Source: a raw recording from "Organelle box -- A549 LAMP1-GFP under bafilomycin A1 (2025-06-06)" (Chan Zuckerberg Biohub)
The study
Live A549 human lung adenocarcinoma cells, with LAMP1 endogenously tagged with GFP, were given bafilomycin A1 (5 or 50 nM), which blocks lysosomal acidification, or the vehicle DMSO. Imaging began about 3 h or 20 h after treatment. The collection has six conditions, one well each, nine fields per well; fields of one well may overlap and are not independent replicates.

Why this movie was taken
It is one field of well 03, uninfected cells given 50 nM bafilomycin A1 20 h before the first frame; it was not chosen for what it shows. Top left: LAMP1-GFP (lysosome marker). Top right: brightfield, one plane. Bottom left: nuclear stain. Bottom right: merge, GFP green and nuclei magenta. Spinning-disk confocal, 0.349 µm per pixel. There are only four frames, at 20, 21.65, 22.65 and 23.65 h after treatment, so cells can move, divide or detach unseen between them. GFP is a maximum projection that may not span the cells' whole depth. Fluorescence is shown at gamma 0.7 with fixed contrast, and the brightest parts can saturate. Bleaching, drift and focus are not corrected. No untreated frame is included.

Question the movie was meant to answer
What are the distribution and appearance of LAMP1-GFP and the state of the cells from 20 h after 50 nM bafilomycin A1, and do they change over the four frames?

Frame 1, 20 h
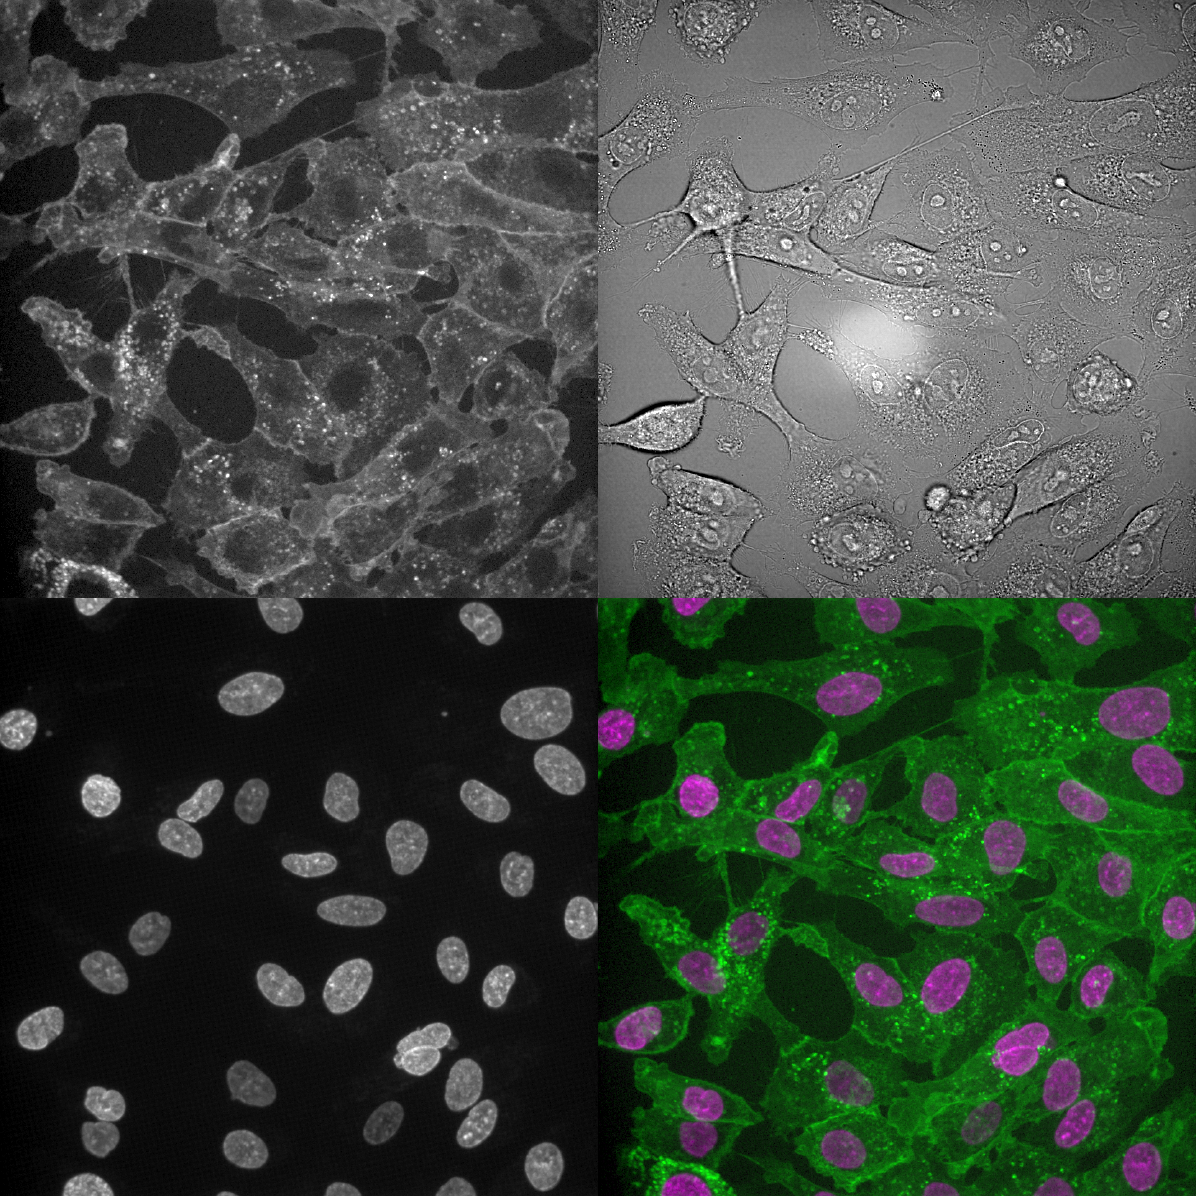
These are A549 lung epithelial cells whose lysosomes carry LAMP1-GFP, a tagged glycoprotein of the lysosomal membrane. Normally the V-ATPase pumps protons into lysosomes, and the acid activates the hydrolases that digest endocytosed and autophagic cargo. New LAMP1 arrives from the Golgi, largely by way of the plasma membrane and endosomes in HeLa cells (PMC13193097). Bafilomycin A1 blocks the pump, so the movie asks how lysosomes and cells look after 20 h without normal acidification, and whether they are still changing. LAMP1 reports membrane, not pH, so the block itself is not visible here.

Most cells now spread LAMP1 between separate cytoplasmic puncta, a strong diffuse haze and bright cell margins, so some is probably at the cell surface, perhaps through lysosome exocytosis or altered recycling. One cell at the lower left edge instead packs bright puncta around its nucleus. In a DMSO field at 20 h, bright puncta beside the nucleus dominate and margins are fainter: puncta hold about 29% of cytoplasmic LAMP1 signal there, against 18% here. A field given 5 nM for 20 h resembles this one, while 50 nM for 3 h resembles DMSO. That fits a slow bafilomycin effect, but with one well per condition it is not proof.

Most cells remain spread and attached, with smooth interphase nuclei and clear nucleoli. Their granular cytoplasm may include undigested vesicles. A few cells are rounded or knobbly-edged, suggesting stress, but DMSO cells show this too. Two nuclei are pressed together and carry small buds. I see no clear mitotic figures, and no widespread nuclear condensation that would indicate mass death.

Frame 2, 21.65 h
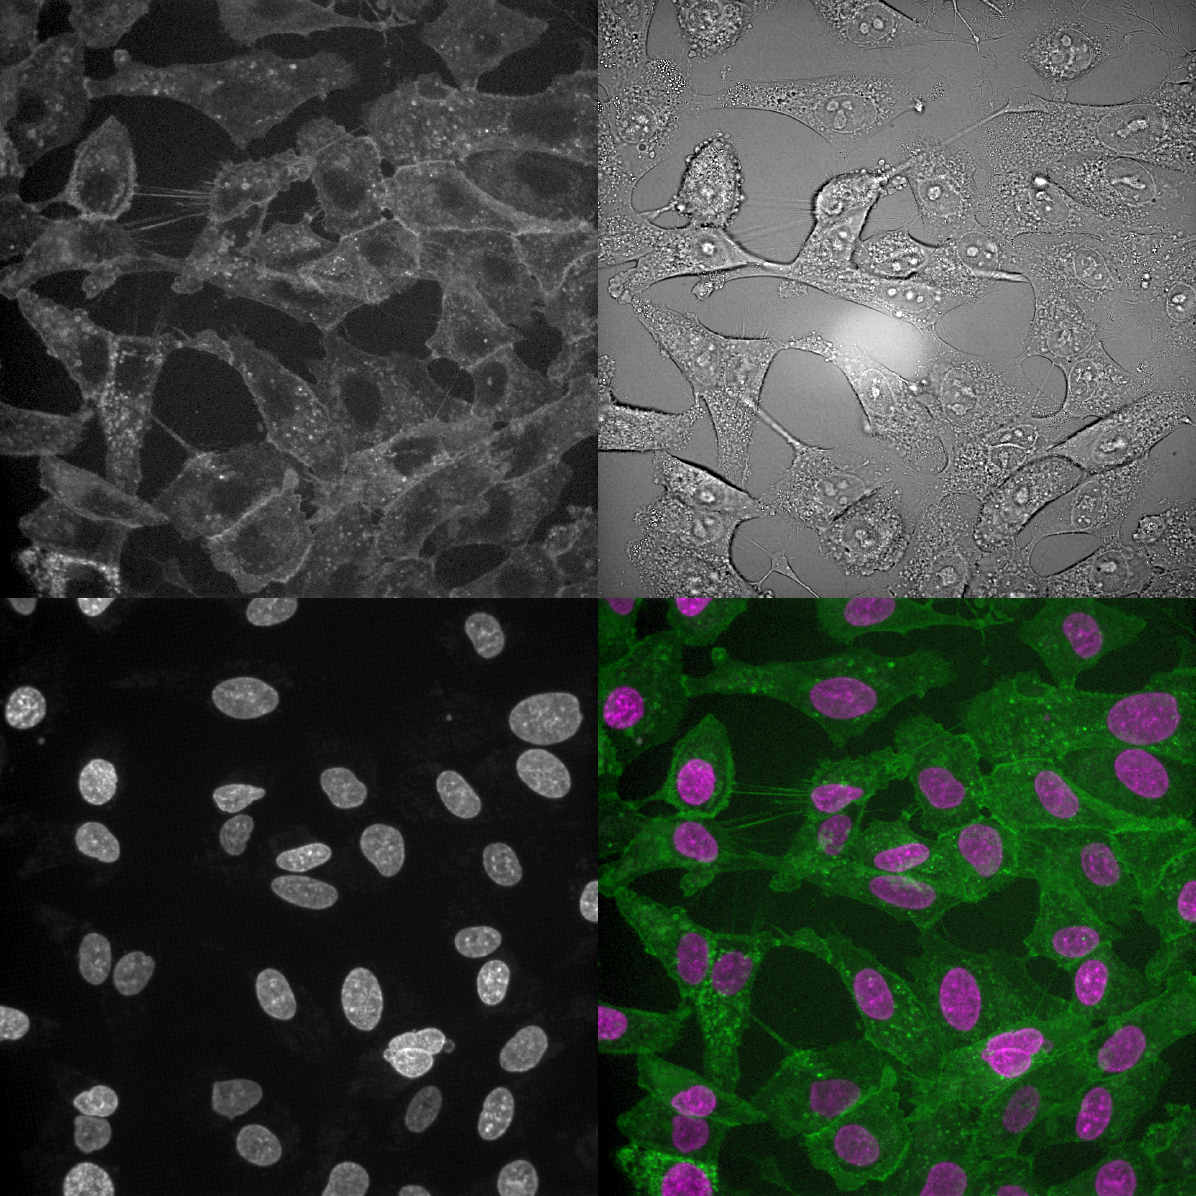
The cells are still migrating and remodelling their adhesions, so about 20 h of bafilomycin has not stopped their motility. In the upper left, neighbours have separated: one nucleus has moved about 28 µm, roughly one and a half nuclear lengths, while two neighbours shifted the other way, and straight, thin threads now span the gap. These are probably retraction fibres, plasma membrane tethers left as cell bodies withdraw. LAMP1-GFP marks them, which strengthens the idea that some LAMP1 is at the surface. One nucleus there has become tapered, perhaps squeezed as its cell contracts.

LAMP1 puncta look fewer and dimmer across the field: the brightest lose about 40% of their contrast, while one long cell-cell border to the right barely changes. Transfer of LAMP1 to the surface could contribute. But puncta in the DMSO field lose about as much over the same interval, so the fall is not specific to bafilomycin and is probably mostly GFP bleaching. I would not call it lysosome loss.

At least two knobbly cells lower in the field have smoothed or flattened, so their earlier shape was probably reversible rather than early death. The star-shaped upper-left cell has instead drawn in most of its arms and become knobbly. The ragged nuclear pair, with small buds, persists without fragmenting further.

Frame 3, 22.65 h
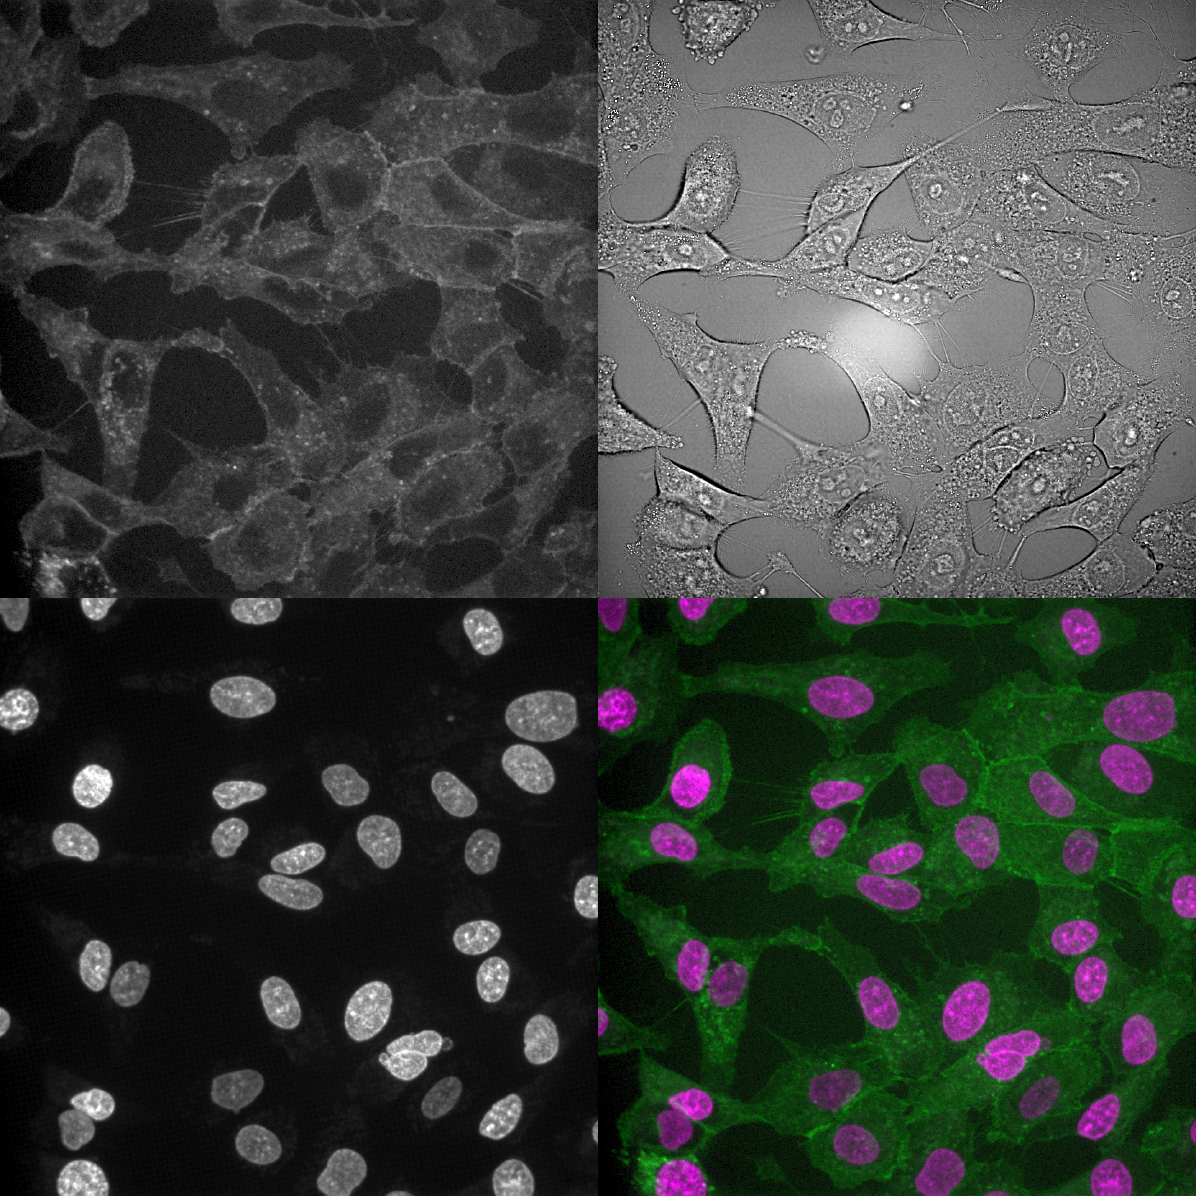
The cells keep cycling between contraction and spreading, so the knobbly edges look like reversible blebbing rather than steady progress to death. The upper-left cell that had drawn in its arms has smoothed most of its surface knobs. Its nucleus looks brighter, but so do most nuclei, by about 30% at the median; relative to them it remains about 1.6 times as bright, so this is not evidence of condensation. Continued dye uptake could explain the general rise. Its neighbour across the gap has lost the knobs at the base of its long process, which is now smooth and taut, and its tapered nucleus is blunter. Fewer fibres are visible across the gap, probably because some detached.

Meanwhile, the elongated lower-right cell, recognisable by its unusually faint nucleus, has become knobbly again: it was knobbly at 20 h and smooth at 21.65 h. It has also pulled back from its lower neighbour, leaving thin fibres. One cell can thus bleb, recover and bleb again. Actomyosin pulling against uneven adhesion could explain both directions.

LAMP1 puncta are dimmer again, as they are in DMSO, while several cell-cell borders remain distinct. Nuclear outlines stay sharp, which argues against gross defocus, so bleaching remains the simplest reading.

The paired nuclei keep small, rim-stained buds resembling micronuclei. Their persistence favours an earlier abnormal division over ongoing apoptotic fragmentation, though that division was not seen.

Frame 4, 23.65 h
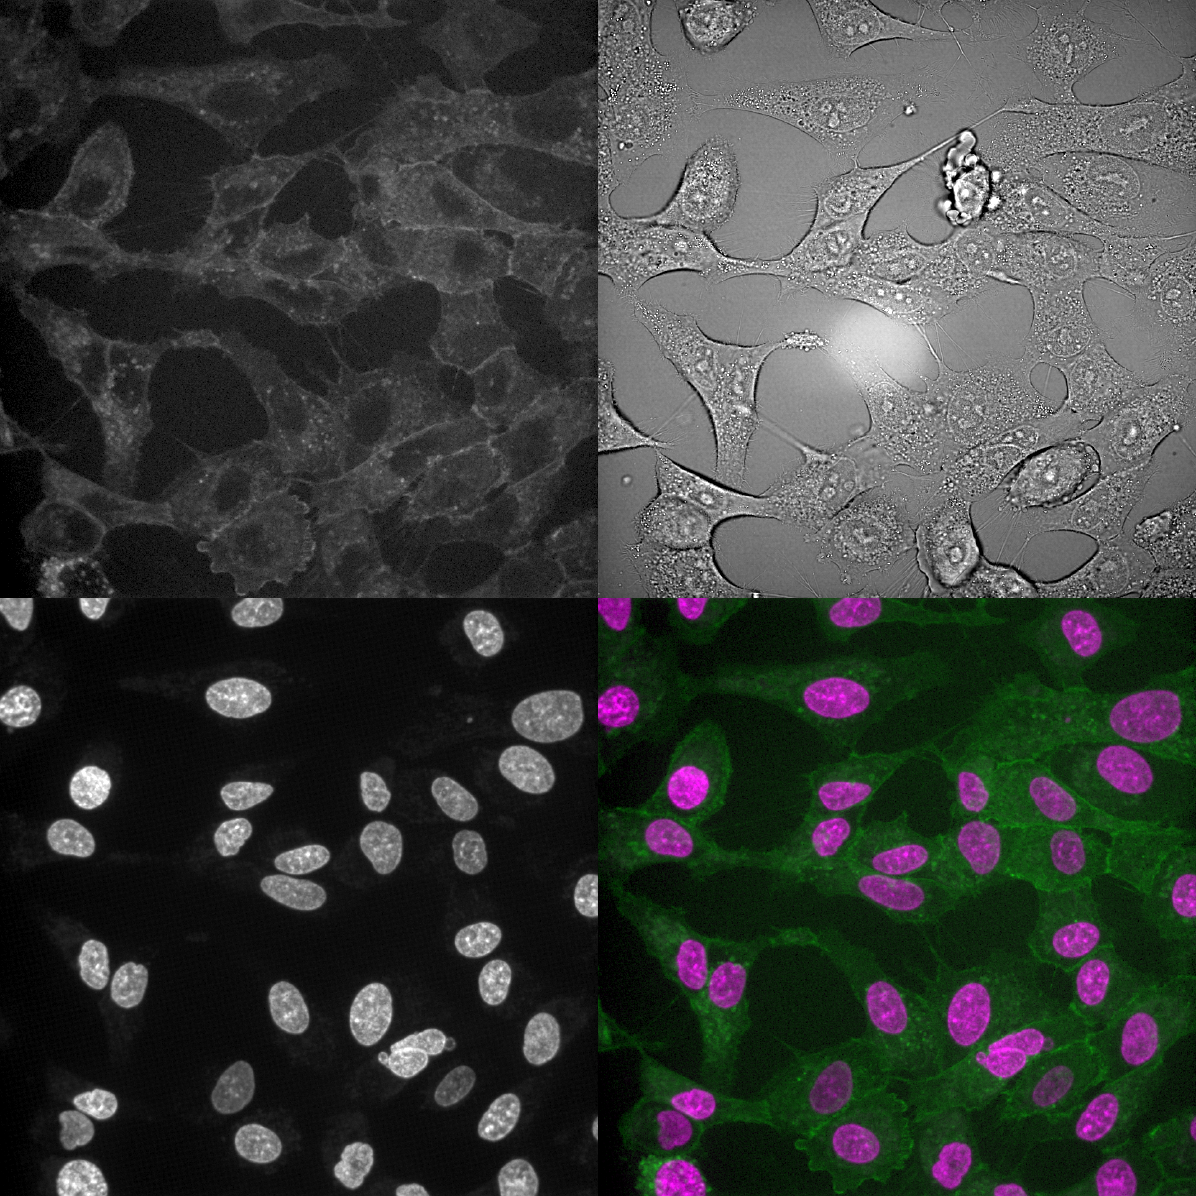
The main event is the abrupt collapse of one cell beside the central group. A flat cell at 22.65 h, it has pulled off its substrate into a refractile body with large blebs, opening a gap where it had spread. Its nucleus has shifted about 10 µm and become angular, with about a third less projected area but nearly unchanged total stain, so it was compacted or tilted without measurable loss of DNA signal. Its chromatin is neither uniformly bright nor fragmented. This probably reflects strong actomyosin contraction with the membrane tearing from its cortex. It could be early apoptosis, but a recoverable retraction is possible. In the DMSO field at the same time, at least a dozen cells have rounded and many bleb, so such collapse does not need bafilomycin; light or culture stress is a possible cause.

Elsewhere, blebbing eases without always meaning recovery. A top-edge cell that was knobbly in every earlier frame is now mostly smooth, and one lower in the field has spread a scalloped, LAMP1-outlined margin. The lower-right cell has lost many knobs too, but it has retracted further, leaving fibres across the gap rather than respreading. A cell at the bottom edge has narrowed, its nucleus shrinking and indenting. The upper-left cell and its nucleus have hardly changed, and the micronucleus-like buds persist.

LAMP1 remains in faint puncta and at margins. It has dimmed further, while nuclear stain has not; DMSO fields dim too, so GFP bleaching is likely. Most cells remain attached at 23.65 h.

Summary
Lysosomes digest cargo in an acid lumen maintained by the V-ATPase, which bafilomycin A1 blocks. LAMP1-GFP marks their membrane, not their pH. At 20 h, LAMP1 was in scattered puncta, a strong diffuse haze and bright cell margins, and most cells were spread with interphase nuclei. A DMSO field at 20 h instead had LAMP1 mainly in bright puncta beside the nucleus. By 21.65 h the puncta were fewer and dimmer; neighbours in the upper left had separated, leaving LAMP1-positive threads, probably retraction fibres. Between 20 and 23.65 h, individual cells became knobbly and then smoothed, or did the reverse, as expected if actomyosin tension and adhesion repeatedly shift. One lower-right cell was knobbly at 20 h, smooth at 21.65 h and knobbly again at 22.65 h; by 23.65 h it had lost many knobs but retracted further. By then a flat cell beside the central group had collapsed into a refractile, blebbed body with a compact nucleus, and a bottom-edge cell had narrowed around an indented nucleus. Most cells stayed attached. LAMP1 dimmed throughout, while median nuclear stain ended about a third brighter.

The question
The movie, read beside its controls, answers this partly. The 20 h frame best shows LAMP1 distribution: puncta, haze and margins, varying between cells. Puncta held about 18–21% of cytoplasmic signal in two fields of this well and 19% at 5 nM, against 29% in DMSO at 20 h and 31% after only 3 h at 50 nM. This supports a slow shift from lysosomal puncta toward diffuse or surface pools with bafilomycin, but each condition is one well. Over the four frames haze fell about 36% and the contrast of the brightest puncta about two thirds. GFP also dimmed in both DMSO fields, so the decline is not drug-specific and is probably mostly bleaching. Cell state is clearer: most cells stay attached with intact nuclei, and many change shape or position; only one collapses dramatically, at 23.65 h. The DMSO 20 h field shows much more rounding and blebbing, so these events cannot be credited to bafilomycin. No mitotic figure is evident, but four frames cannot measure division, and acidity was not measured.

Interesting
1. The 20 h bafilomycin fields carry more LAMP1 in haze and margins than 20 h DMSO or 3 h bafilomycin fields. LAMP1 may accumulate at the surface because its delivery from endosomes to lysosomes is slowed: in HeLa cells, losing Arl8b sends LAMP1 back to the surface (PMC13193097). Whether bafilomycin acts this way is a guess. Confidence is moderate for the difference, low for the mechanism. Surface LAMP1 antibody on unpermeabilised cells, with z-stacks and replicate wells, would test this.

2. Knobbly edges often reverse, and one cell blebbed, recovered and blebbed again, while another collapsed within an hour. Collapse was far commoner in the DMSO 20 h field, so imaging light is a candidate cause; blebbing is one recognised sign of phototoxicity (PMC11567556). Reversal is well supported; the cause and the collapsed cell's fate are unknown. Comparing never-illuminated fields of the same wells, then imaging with caspase-3/7 and membrane-integrity dyes with and without a ROCK inhibitor, would separate these.

3. Two nuclei pressed together keep small, rim-stained buds in all four frames. They suggest micronuclei from an earlier faulty division in one binucleate cell, though two overlapping cells remain possible. Confidence is high for persistence, low for origin. Lamin B1, γH2AX and membrane staining, plus counts in DMSO wells, would test both origin and any drug link.

